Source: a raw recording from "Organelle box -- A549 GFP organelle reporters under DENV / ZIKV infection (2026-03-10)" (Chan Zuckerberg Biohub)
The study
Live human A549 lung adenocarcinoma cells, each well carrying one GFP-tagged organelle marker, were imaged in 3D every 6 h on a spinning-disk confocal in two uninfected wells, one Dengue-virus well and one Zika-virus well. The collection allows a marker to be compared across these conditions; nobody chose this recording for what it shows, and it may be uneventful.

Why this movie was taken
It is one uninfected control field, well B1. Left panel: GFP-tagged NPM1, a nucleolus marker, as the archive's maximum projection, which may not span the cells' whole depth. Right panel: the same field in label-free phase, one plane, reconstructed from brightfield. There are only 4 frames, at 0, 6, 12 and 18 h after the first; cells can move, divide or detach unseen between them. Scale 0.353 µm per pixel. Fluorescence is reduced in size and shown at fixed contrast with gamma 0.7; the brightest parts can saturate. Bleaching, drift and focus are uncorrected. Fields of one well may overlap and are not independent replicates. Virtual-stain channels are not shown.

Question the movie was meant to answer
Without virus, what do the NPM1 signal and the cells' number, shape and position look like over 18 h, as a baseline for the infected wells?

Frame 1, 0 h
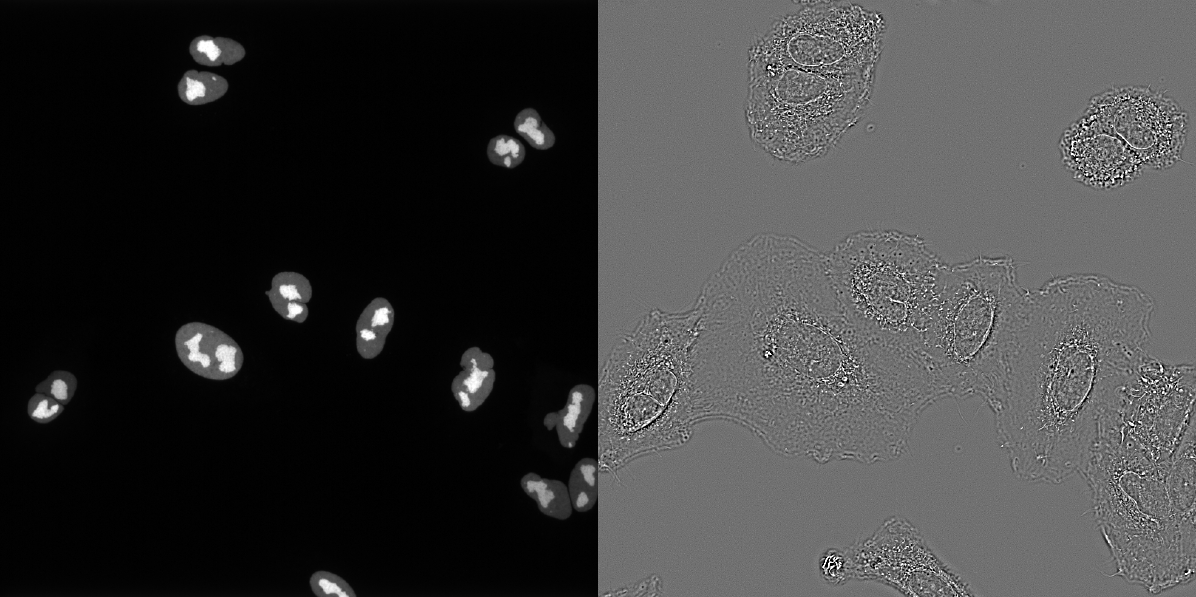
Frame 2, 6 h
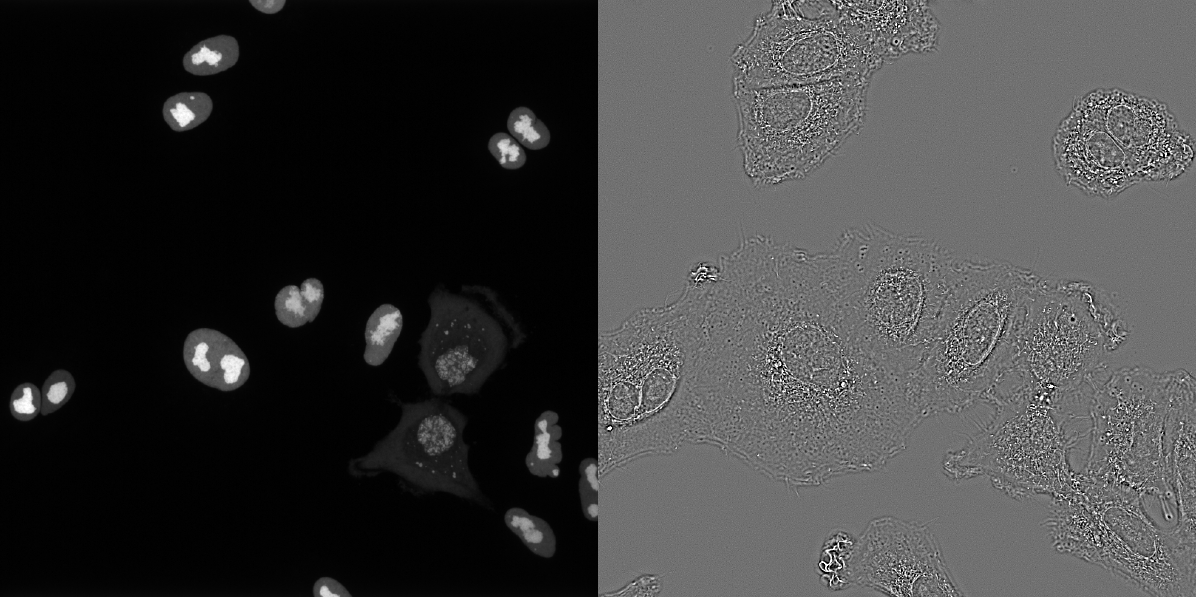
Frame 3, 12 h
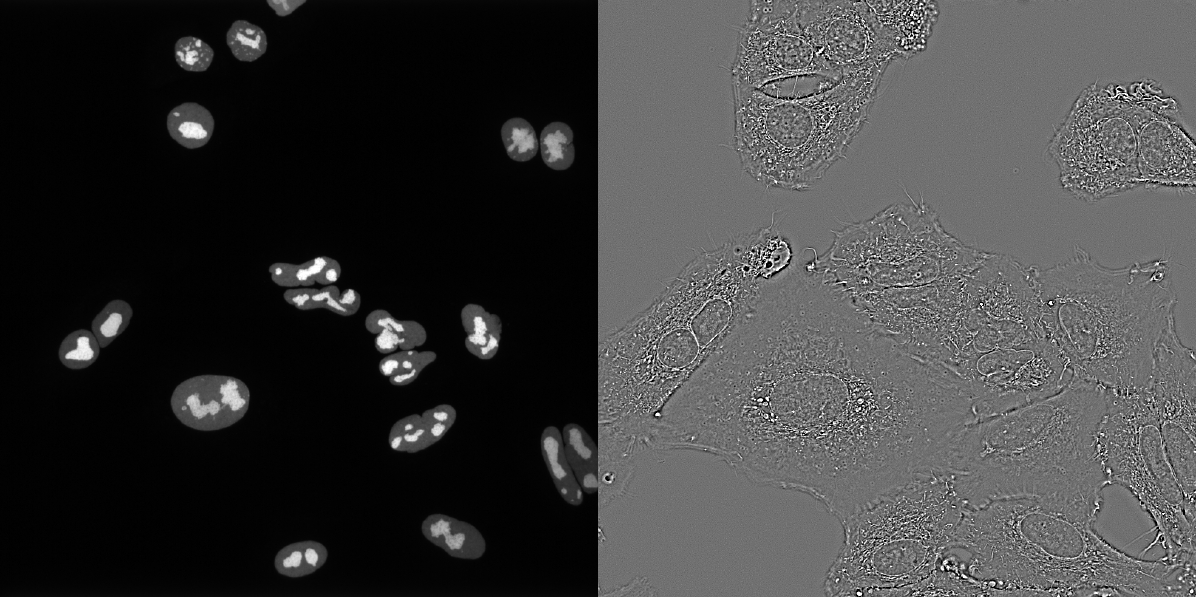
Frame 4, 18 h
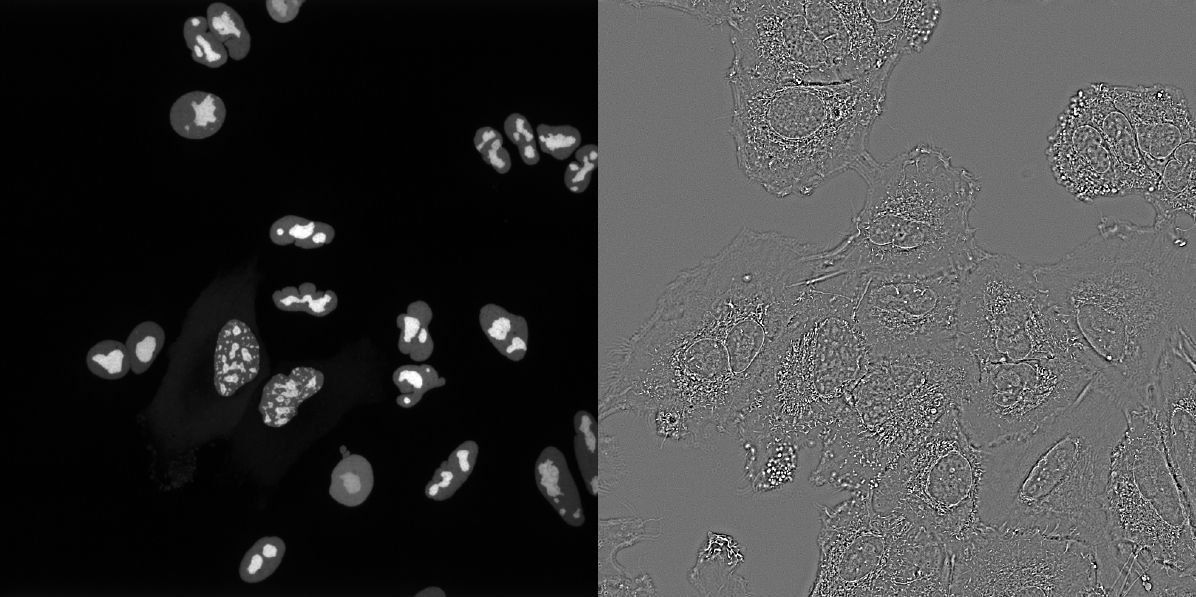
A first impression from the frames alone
A nucleus keeps its nucleolus but holds an unusually large share of NPM1 in the nucleoplasm. Its nucleoplasm is brighter than its neighbours' and its one nucleolus is only about twice as bright as the nucleoplasm, against five to six times typically. The nuclear outline is smooth and there is no cytoplasmic haze, which argues against envelope breakdown. NPM1 partitioning depends on its concentration, oligomerisation and rRNA partners, so a cell-to-cell difference in tag dosage or binding is plausible; nucleolar stress or early prophase remain possible. A similar top-edge nucleus since 6 h and persistent examples in other uninfected fields favour a stable state. This could be mistaken for a viral effect.

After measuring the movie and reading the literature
Two lasting NPM1 distribution classes in A549 cells
One uninfected nucleus with pale nucleoli resembles a second group of cells, seen in all five other movies opened, in which the tagged nucleolar protein NPM1 is spread more evenly through the nucleus and which usually keep that pattern over hours and after dividing.

The target nucleus is seen once, and nothing here identifies a gene or molecule; its stability and the cause are untested.

NPM1 normally crowds into the nucleolus. In most of these A549 nuclei the tagged protein is about five times more concentrated there than in the nucleoplasm. The nucleus below the giant cell's daughters differs: nucleolus 0.424, nucleoplasm 0.218, ratio 1.95, dark cytoplasm, ordinary total signal and a closed outline in phase. The observation is correct, apart from a small bleb at its edge.

It is unusual only in this field. Over six movies and 336 nucleus-frames the ratio has two peaks, 1.94 and 4.83, also in each time point alone. The target lies mid low peak. Low nuclei make up 18-48% in five of five other movies, uninfected and infected, and 1 of 54 here. Infection is not needed.

The class mostly lasts. In 120 strict 6 h links, 30 of 30 low nuclei stayed low, and 80 of 83 high stayed high, three passing to intermediate. Five of five low divisions followed by eye gave two low daughters, two through visible cytokinesis. Against this, two apparent high-to-low changes, in other2 and other5, could not be resolved from replacement by another cell. One lineage stayed intermediate, so two classes is a simplification. Neighbours rarely mix classes when frames are pooled, but the last frame alone is not significant, p=0.07.

Amount does not explain it. At matched mean signal, low nuclei hold less in the nucleolus and more in the nucleoplasm. The reader's dosage idea is not supported; the stable-state and binding ideas fit better. I infer a mixed reporter population, some cells carrying tagged NPM1 that nucleoli hold less well. NPM1 forms missing the C-terminus or a basic stretch look like this in HeLa (PMC3902904), and edited populations can carry mixed alleles (PMC11037917). What is left as new is lasting classes in one live reporter population.

A maximum projection could hide part of a nucleolus, but cannot also brighten the nucleoplasm beside normal neighbours. Raw stacks were unavailable.

For the target a pre-division fall remains possible, about 10%: two ordinary nuclei here fell to 2.5 and 3.1 at 6 h, with paired nuclei there at 12 h. Their nucleoli were brighter and more ragged.

Practical point: the share of low cells varies by field and could pass for a viral effect, so contrast should be compared within class. Genotyping sorted cells and staining untagged NPM1 would decide.

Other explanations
Late G2 / early prophase (about 10% for the target; rejected for the class). FOR: two high-class nuclei in this field fell from 4.66 to 2.53 and 5.17 to 3.10 at 6 h, with paired nuclei there at 12 h; the target is large (89th percentile of low-class area). AGAINST: theirs were ragged, brighter nucleoli (0.55-0.60), ratios stayed above 2.5 and were back to about 5 one interval later; low-class cells last up to 18 h (other4, 1.59, 1.69, 1.93, about 2.1).

Nucleolar stress (about 4%). FOR: stress moves NPM1 to the nucleoplasm (PMC5133708). AGAINST: 30/30 links and five low-to-low divisions. A heritable non-genetic state is not excluded.

Tag dosage (about 3% as sole cause). AGAINST: no relation with total; medians 384 low, 429 high. The tagged-to-untagged ratio is untested.

Viral effect: not needed, since 53 low nucleus-frames in the three other uninfected movies (two of them a dividing pair) have no virus. Virus effect on class frequency is untested.

Artefact of projection, focus or display (under 3%). A maximum projection that misses slices can dim a nucleolus, but cannot also raise the nucleoplasm by 1.6 times beside normal neighbours in the same image. Defocus dims whole fields (other10 frame 2, nucleoplasm/nucleolus 0.10/0.34) yet both classes remain. Saturation would lower the high-class ratio, not create low nuclei. The frame excerpting (6 h) does limit tracking. Raw stacks were not available to check.

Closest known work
Nearest: PMC3902904 (opened). In HeLa cells EGFP-Flag B23.1 is mainly nucleolar; B23.2, lacking the C-terminal 35 residues, is in nucleoplasm and nucleolus and more mobile; B23.3 is mainly nucleolar but clearly nucleoplasmic. Same: NPM1 forms differing in RNA binding show patterns like the two here. Differs: transient expression of known variants. Left as new: two lasting classes within one live reporter population, kept through the divisions followed.
PMC11037917 (opened): split-mNeonGreen edited cells carry diverse genotypes (tag, mutated tag, indel, wild type), so cloning is advised. Same: mixed tagged populations. Differs: iPSCs; passages read do not concern NPM1 partition.
PMC5133708 (opened): stress, or Trp288/Trp290 mutation, gives nucleoplasmic NPM1. Differs: acute or engineered change.
PMC5838202 (opened): nucleoplasmic and nucleolar NPM1 pools and oligomers in HeLa; biochemistry.
PMC4786410, PMC5827731, PMC6265330, PMC13663732 (abstracts only): oligomerisation, R-motifs, SURF6 and rRNA hold NPM1 in nucleoli; no clonal classes in the abstracts.

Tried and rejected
Dosage as cause, tested against total and matched signal: rejected. Class independence of neighbours in frame 4 alone: not significant, p=0.07. Relaxed tracking: candidate switches checked in images, two mislinks (other4, other10), other5 unresolved; other2's left-edge case also unresolved. Origin of the target: an ordinary nucleus at (453,536) at 12 h (ratio 4.45) has no certain match at 18 h, so a change in that cell is not excluded; a bottom-edge nucleus at 18 h may be it instead. Two "low" objects in other4 frame 2 are one dividing pair; they are included in a check's counts and excluded in checks. Virus effect on class frequency was not tested: one field per infected well. No paper on heritable NPM1 partition classes was found.

